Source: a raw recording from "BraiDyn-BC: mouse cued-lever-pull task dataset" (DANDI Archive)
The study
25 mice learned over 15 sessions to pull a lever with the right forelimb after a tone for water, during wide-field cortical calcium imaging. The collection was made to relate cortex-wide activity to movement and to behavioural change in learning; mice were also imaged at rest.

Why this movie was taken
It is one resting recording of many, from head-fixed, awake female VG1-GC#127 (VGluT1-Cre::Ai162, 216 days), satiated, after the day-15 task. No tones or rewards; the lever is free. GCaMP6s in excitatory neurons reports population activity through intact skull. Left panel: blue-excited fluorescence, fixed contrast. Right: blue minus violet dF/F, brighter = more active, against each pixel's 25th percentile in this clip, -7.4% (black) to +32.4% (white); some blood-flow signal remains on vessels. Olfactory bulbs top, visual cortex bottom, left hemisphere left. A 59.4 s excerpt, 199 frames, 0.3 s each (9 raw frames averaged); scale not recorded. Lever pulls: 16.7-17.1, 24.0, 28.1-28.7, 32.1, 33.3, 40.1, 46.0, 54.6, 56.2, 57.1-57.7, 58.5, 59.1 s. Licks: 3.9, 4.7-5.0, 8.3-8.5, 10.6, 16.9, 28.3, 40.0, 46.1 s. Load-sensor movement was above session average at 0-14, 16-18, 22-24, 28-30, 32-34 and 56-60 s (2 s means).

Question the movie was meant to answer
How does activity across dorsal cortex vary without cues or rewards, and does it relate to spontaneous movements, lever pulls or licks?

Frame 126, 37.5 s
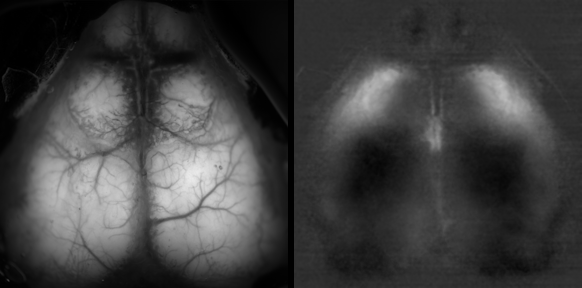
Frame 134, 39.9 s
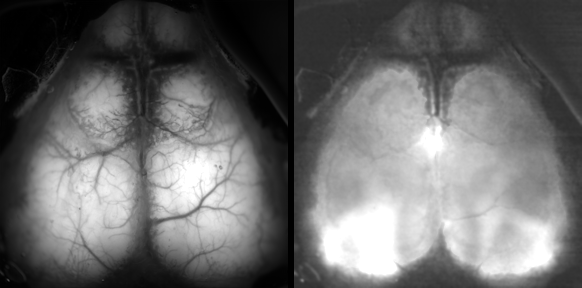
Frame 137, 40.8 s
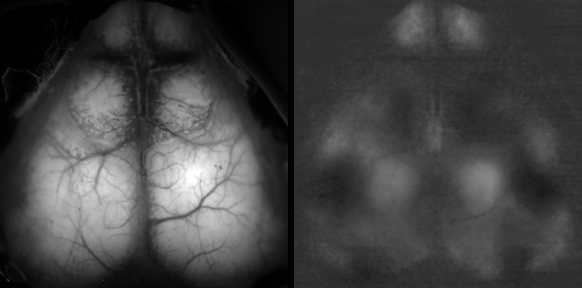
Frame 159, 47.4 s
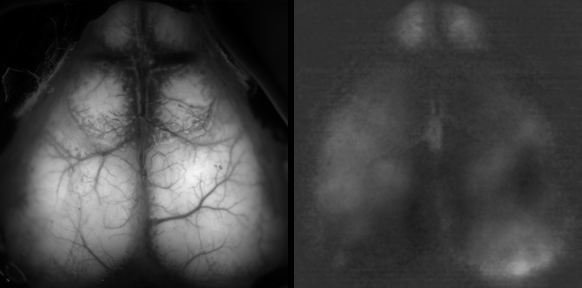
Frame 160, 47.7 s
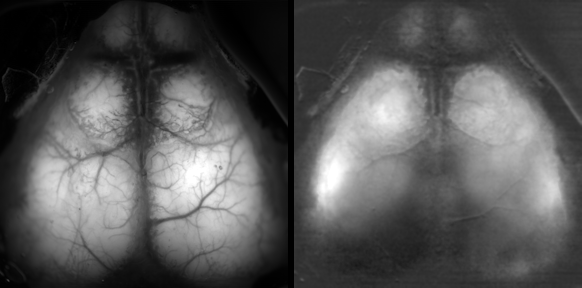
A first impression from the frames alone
Abrupt bilateral frontal-lateral surges without a recorded action, confined to the later part of the clip. Seen: at 36.0, 36.9, 38.4, 47.7, 50.7 and 53.4 s frontal and lateral cortex rise by roughly 15-25% within one 0.3 s step. No pull or lick is recorded and 2 s load averages are not raised. Notes report little change in the violet-excited reference and a brain shift worth only about 1%. Earlier low-movement gaps (14-16, 18-22, 24-28, 30-32 s) contain no such event, so low movement alone does not produce them. Inference: candidates are brief twitches or facial movements, internally generated population bursts as the mouse disengages, or abnormal synchrony. Known: interictal-like events occur in some other GCaMP6 lines (PMC5604087), but this line was not tested there.

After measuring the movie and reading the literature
Brief flashes across front and sides of cortex
In one minute from a resting mouse, the front and sides of both brain halves brightened together six times in 18 seconds with no recorded lever pull or lick, five of them lasting about half a second; similar flashes appear in two other sessions of this mouse, and whether they are small unseen movements, epilepsy-like bursts or normal drowsy activity is untested.

What would settle the cause could not be tested: 30 Hz frames, the violet channel, full-rate load and lever signals, video, pupil and field potential were not available. What follows is what can be seen.

The surges are real. In 6 of 6 listed cases frontal and lateral cortex of both hemispheres brightened by about 11-24% in one 0.3 s frame, equally in uncorrected fluorescence. Five faded within about half a second; the sixth merged into activity at a later pull. Central parietal cortex joined in 5 of 6; visual cortex rose little. The six maps are alike, but weaker versions accompany activity near pulls, including 28.5 s, so the pattern is not exclusive to action-free moments.

Processing could not plausibly have made them. Averaging nine raw frames hides rise time and can blend neighbouring peaks, so it widens rather than invents events; the baseline choice sets the zero level, not the jumps. A 0.1-0.2 pixel image shift at each surge affects skull and cement equally, reverses when posterior cortex brightens, and is too small to matter. The excerpt does create 'only in the later part': that is one minute's description.

The same map recurs in 2 of 2 other sessions of this mouse, giving 11 events, though day-4 events are broader. One of three other mice has many narrow frontal peaks; two have no such cluster.

Are they unseen movements? On day 4, 3 of 3 events fall by a pull, and in mouse #63 7 of 8 frontal jumps do. But across this mouse only 4 of 11 are near a pull, and in this clip none of six; all its large frontal jumps together match chance (p=0.75). No pull here fell in the quietest load bins, where four surges lie. Most pulls lack the map (25 of 29). Small facial or whisker movements remain possible but unshown.

Are they epilepsy-like? Steinmetz and colleagues (PMC5604087) described large, brief, bilateral, antero-lateral events in some GCaMP6 lines. These look similar, in some mice and not others. But the dataset's authors report no such activity (figure not seen), and nothing electrical was recorded in this movie.

Normal synchrony in quiet wake also remains, although earlier quiet gaps lack it and the load test is borderline (p=0.018 or 0.067).

I put twitch or micro-arousal at 38%, epilepsy-like at 35%, ordinary synchrony at 20%, artefact or blood flow at 7%. What may be new is a similar-looking case in this line; a cited paper I could not open may already report it.

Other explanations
1) Interictal-like discharge, about 35%. FOR: antero-lateral, bilateral, >10% dF/F, brief, 0.9-9.3 s apart, about 0.1/s; large narrow peaks in this clip and in #63, none in #85 and #105. AGAINST: authors report none; width unresolved; 4 of 11 events near pulls (unless it drives a jerk); day-4 events broader; 53.4 s not brief; maps vary (36.9 v 53.4 s r 0.66). No electrical test.
2) Normal synchrony of quiet or drowsy wake, about 20%. FOR: 5 of 6 in bins of 0.5 or less; cortex dim just before several. AGAINST: earlier quiet gaps and #85 at rest lack them; olfactory bulb rank at surges 0.06-0.71, inconsistent; load p depends on the null. No pupil or EEG.
3) Motion, illumination, registration or display artefact, about 5%: shift far too small, maps regional, bulbs and visual cortex often unchanged. Out-of-brain edge rises 3-7%, taken as scattered light.
4) Blood flow, about 2%: too fast; violet channel itself not seen.

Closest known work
PMC5604087 (opened), Steinmetz 2017, the nearest: antero-lateral, nearly always bilateral, >10% dF/F, brief, 0.1-0.5 Hz, separate prominence-width cluster. Differs: mostly Emx1-Cre;Camk2a-tTA;Ai93; 1/5 Slc17a7-Cre;Camk2a-tTA;Ai93; 0/7 Slc17a7-Cre;Ai95; Ai162 not in its tables; LFP there, none here; no obvious behaviour there. Left as new: similar-looking events in one VGluT1-Cre::Ai162 mouse (possibly a second), some near pulls, without electrical proof.
PMC13326863 (passages opened): whisker bouts with subtle whole-body twitches; no cortex-wide map.
PMC12307678 (opened): same dataset, states absence.
PMC6510533 and PMC5550430 (abstracts only): midline-weighted bilateral fluctuations; drug-induced interictal events in V1.
PMC6086366 (Daigle 2018, cited by the authors for such events): could not be opened; it may already cover this line.

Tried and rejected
Brain shift as evidence of a twitch: rejected, equal on skull and cement. First registration script failed, replaced with an injected-shift check (0.15 px read as 0.16). Midline vessel brightness: confounded by bright flanks. Bulb dimming as a low-arousal sign: inconsistent. Load test: not decisive. The 39.9 s jump by a lick and pull has another, posterior map (r -0.34 to 0.05), not counted. My earlier statements that the 54.6 s pull was in a 0.1 load bin and that hindlimb cortex is usually spared were wrong and are withdrawn. ROIs were fixed pixel boxes; no atlas alignment, no numerical map comparison between mice.

